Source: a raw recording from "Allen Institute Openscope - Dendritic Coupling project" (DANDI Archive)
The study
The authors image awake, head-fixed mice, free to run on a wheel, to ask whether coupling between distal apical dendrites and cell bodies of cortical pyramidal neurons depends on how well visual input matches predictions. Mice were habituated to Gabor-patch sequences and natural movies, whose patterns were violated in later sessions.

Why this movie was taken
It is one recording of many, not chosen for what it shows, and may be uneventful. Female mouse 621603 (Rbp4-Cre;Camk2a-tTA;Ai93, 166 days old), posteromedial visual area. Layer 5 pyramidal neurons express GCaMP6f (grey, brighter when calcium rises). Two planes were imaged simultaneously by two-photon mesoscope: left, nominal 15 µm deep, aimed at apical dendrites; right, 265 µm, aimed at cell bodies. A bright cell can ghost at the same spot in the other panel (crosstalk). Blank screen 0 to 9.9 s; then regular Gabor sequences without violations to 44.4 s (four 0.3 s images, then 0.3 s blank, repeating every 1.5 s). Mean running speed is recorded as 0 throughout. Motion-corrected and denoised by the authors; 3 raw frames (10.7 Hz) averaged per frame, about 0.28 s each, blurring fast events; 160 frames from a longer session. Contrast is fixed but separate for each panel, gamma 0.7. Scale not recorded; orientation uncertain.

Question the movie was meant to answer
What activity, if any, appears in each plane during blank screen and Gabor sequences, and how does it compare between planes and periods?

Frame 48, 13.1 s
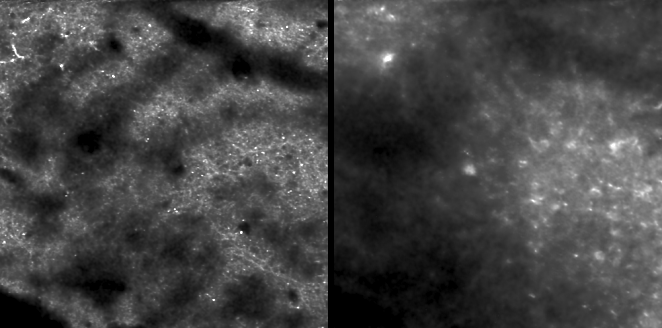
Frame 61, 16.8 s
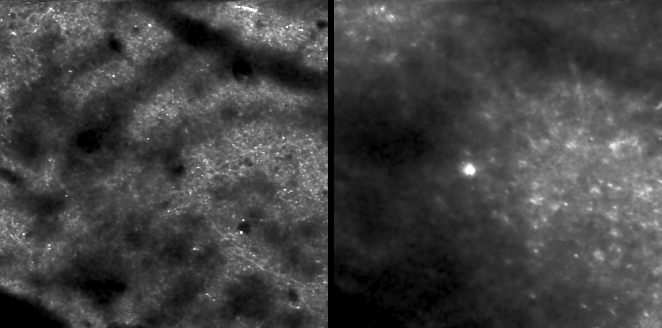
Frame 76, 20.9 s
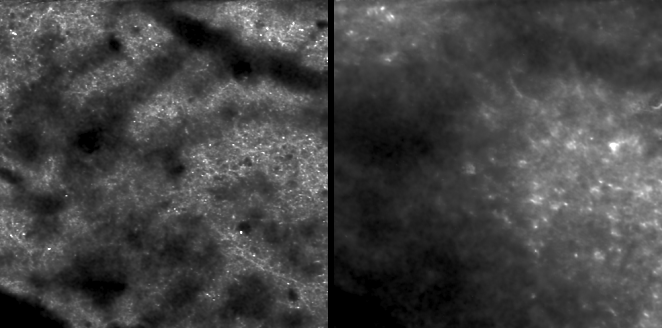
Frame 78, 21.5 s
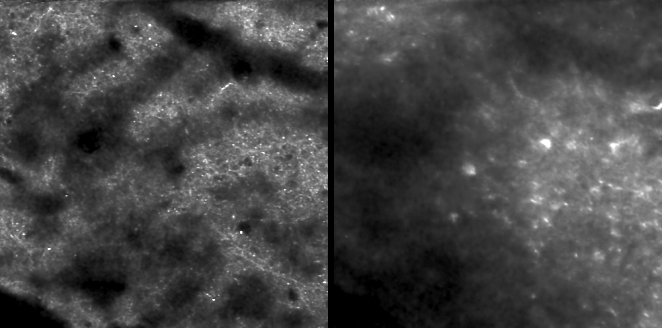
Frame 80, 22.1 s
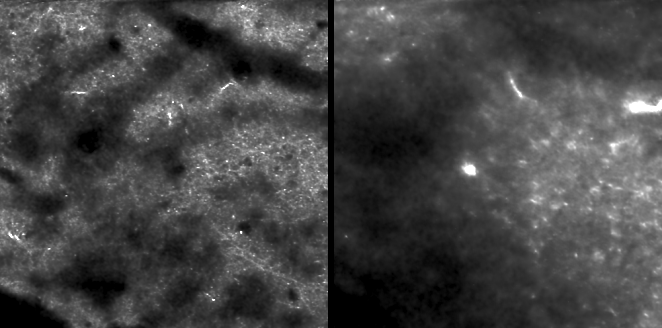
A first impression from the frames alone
Similar deep flares at one spot, with tuft branches lit only once. Seen: at 13.1 s a deep patch profile flares while long and forked superficial branches over the patch light with it. At 40.5-40.8 s a profile at the same position, with similar shape and nearly the same brightness, flares and the branches above stay dark. The branches have no matching deep shape, so crosstalk does not explain the first event. Established: tuft invasion by somatic spikes is variable in layer 5 neurons (PMC6974354). Inference: the same cell may couple to its tuft conditionally, for example with burst pattern or coincident layer 1 input. Two different cells, or tuft branches shared by chance, remain possible. The movie contains no violations, so violation cannot be what gates it here.

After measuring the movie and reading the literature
Two deep flares, probably from different neighbouring cells
A deep spot in mouse visual cortex flared six times in 44 seconds and only once together with a set of six surface dendrite pieces, but the two brightest flares differ in shape, so they probably involve different neighbouring neurons and do not show one neuron changing its link to its surface branches.

What cannot be tested comes first: no z-stack, full-rate trace or full session was available, so whether any branch belongs to the deep profile is unknown.

Layer 5 pyramidal neurons send a trunk up to a tuft in layer 1. If one neuron fired twice and lit its tuft once, that would show conditional coupling. The first reader proposed this for a spot in the field corner.

Half of the observation holds. Lobe A of the spot flares six times, and six superficial pieces light with one of the six. At 13.1 s they rise with it by 22-59 robust SD, without crosstalk. At 40.5-40.8 s a flare of similar integrated size leaves them dark.

The claim of similar shape fails. The first flare is one compact blob; the second has a second lobe 78-98% as strong as the first, against 3-18% before. Registration is within 0.1 px and no progressive focus shift was found. Thin processes appear to converge here. I infer neighbouring trunks of more than one neuron, at about 70%.

Several measurements go against me. Lobe A lights in both events. Outside the event, the lobes correlate 0.85 late in the movie (0.24 early), and the decay ratio depends on the baseline. Overall footprint correlation between the two events, 0.83, lies within the repeat range of a single bright cell, 0.80-0.91.

Lobe A also flares at about 7.0 and 9.5 s, blank screen, with a footprint like the 13.1 s event and the six pieces dark. These flares are 27-39% as large when integrated, so loss of small events on the way to the tuft would be enough, if it is one cell.

In this mouse, 3 of 4 multi-branch bursts coincide with a deep flare, against 0.55 expected; other thresholds give 3/5 to 4/5. All come from two of three recordings. Another mouse gave 4 of 4, not beyond chance.

Processing could matter. Display clipping flattens event 1 and hides its peak; three-frame averaging hides order and onset; projection to a gamma-scaled 8-bit picture and shrinking blur close profiles; the authors' denoising may share signal between frames or change footprints, and raw data were not available. Clipping cannot create the lobe difference. A 44 s excerpt gives one tuft event, too few for a coupling probability.

The record poses the coupling question without an answer, and no dataset paper was found. Francioni et al. 2019 traced V1 neurons: branches fire together and about 40% of somatic events fail to reach the distal tuft. This movie fits that and adds nothing secure.

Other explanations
(1) Same cell in the named pair, tuft coupling conditional: about 15%. For: shared lobe A; similar patch-integrated size, so size alone would not explain the difference; late A-B correlation 0.85. Against: lobe B nearly absent in event 1.
(2) Mixed: lobe A's cell fires in both, with a second cell adding B in event 2. Included in my 70%; it would still leave A firing without its tuft. Not separable here.
(3) Same cell at frames 26, 35-36 and 48, with smaller events failing to reach the tuft (known attenuation): about 40% that it is one cell. For: footprints agree 0.84-0.86; frame 26/35 integrated patch dF is 49,080 and 33,806 against 125,252, so smaller events lack tuft signal. Awkward: A is 169-170 units there with branches near 0, but only 141 at frame 47 with branches at 21-75 across frames 47 and 50; frame 47 may average the onset of a much larger event.
(4) Event 1 and the branches coincide by chance: about 8%. The best-correlated deep pixels are in this patch (r 0.73 at (67,50), 0.62 at (54,53)), but this is one event.
(5) Crosstalk: under 3% for the six pieces.
(6) Focus change: about 5%; no progressive shift seen, a brief few-micrometre movement during a flare not excluded.
(7) Processing: see full report.

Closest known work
PMC6974354 (Francioni 2019, eLife; opened at passages): V1 layer 5, awake, semi-simultaneous soma, trunk and tuft imaging of identified single neurons. Tuft branches of one neuron light together (r 0.92); about 40% of somatic transients attenuate before the distal tuft, mostly small ones but some relatively large; 1.4% of tuft events lack a somatic event; coupling unchanged by stimulus or running. Same: multi-branch co-activation with a deep event, and deep events without tuft signal. Different: area PM, crowded deep profile, no traced link here. What is left as new: nothing secure; at most one untraced example in PM. PMC10192216 (opened at passages): same lines, unpaired planes. Abstracts only: PMC10860604, PMC13537764, PMC11677229.

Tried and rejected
Broad-window footprint correlation as identity test: poor discrimination (up to 0.88 across events, shared blur). NMF of the patch: a B-lobe component peaks near frame 146, but the blob component is active in both events, which goes against a clean split. Template regression: event 1 alone explains R2 0.64 of event 2; four templates together 0.76, so no model fits well. Isolated bright cell as yardstick: four of its flares agree at 0.80-0.91, but it is clipped (99 px) and the patch events 48 and 147 agree at 0.83 by the same method, inside that range: this goes against my reading. Lower-left process (67,50) as marker of the tuft-coupled cell: clear at frame 48 but not distinct at unclipped frame 47. Two first attempts at the yardstick failed with errors. My first draft called B an independent source and gave different sources 85%; the late A-B correlation of 0.85 made me narrow this.

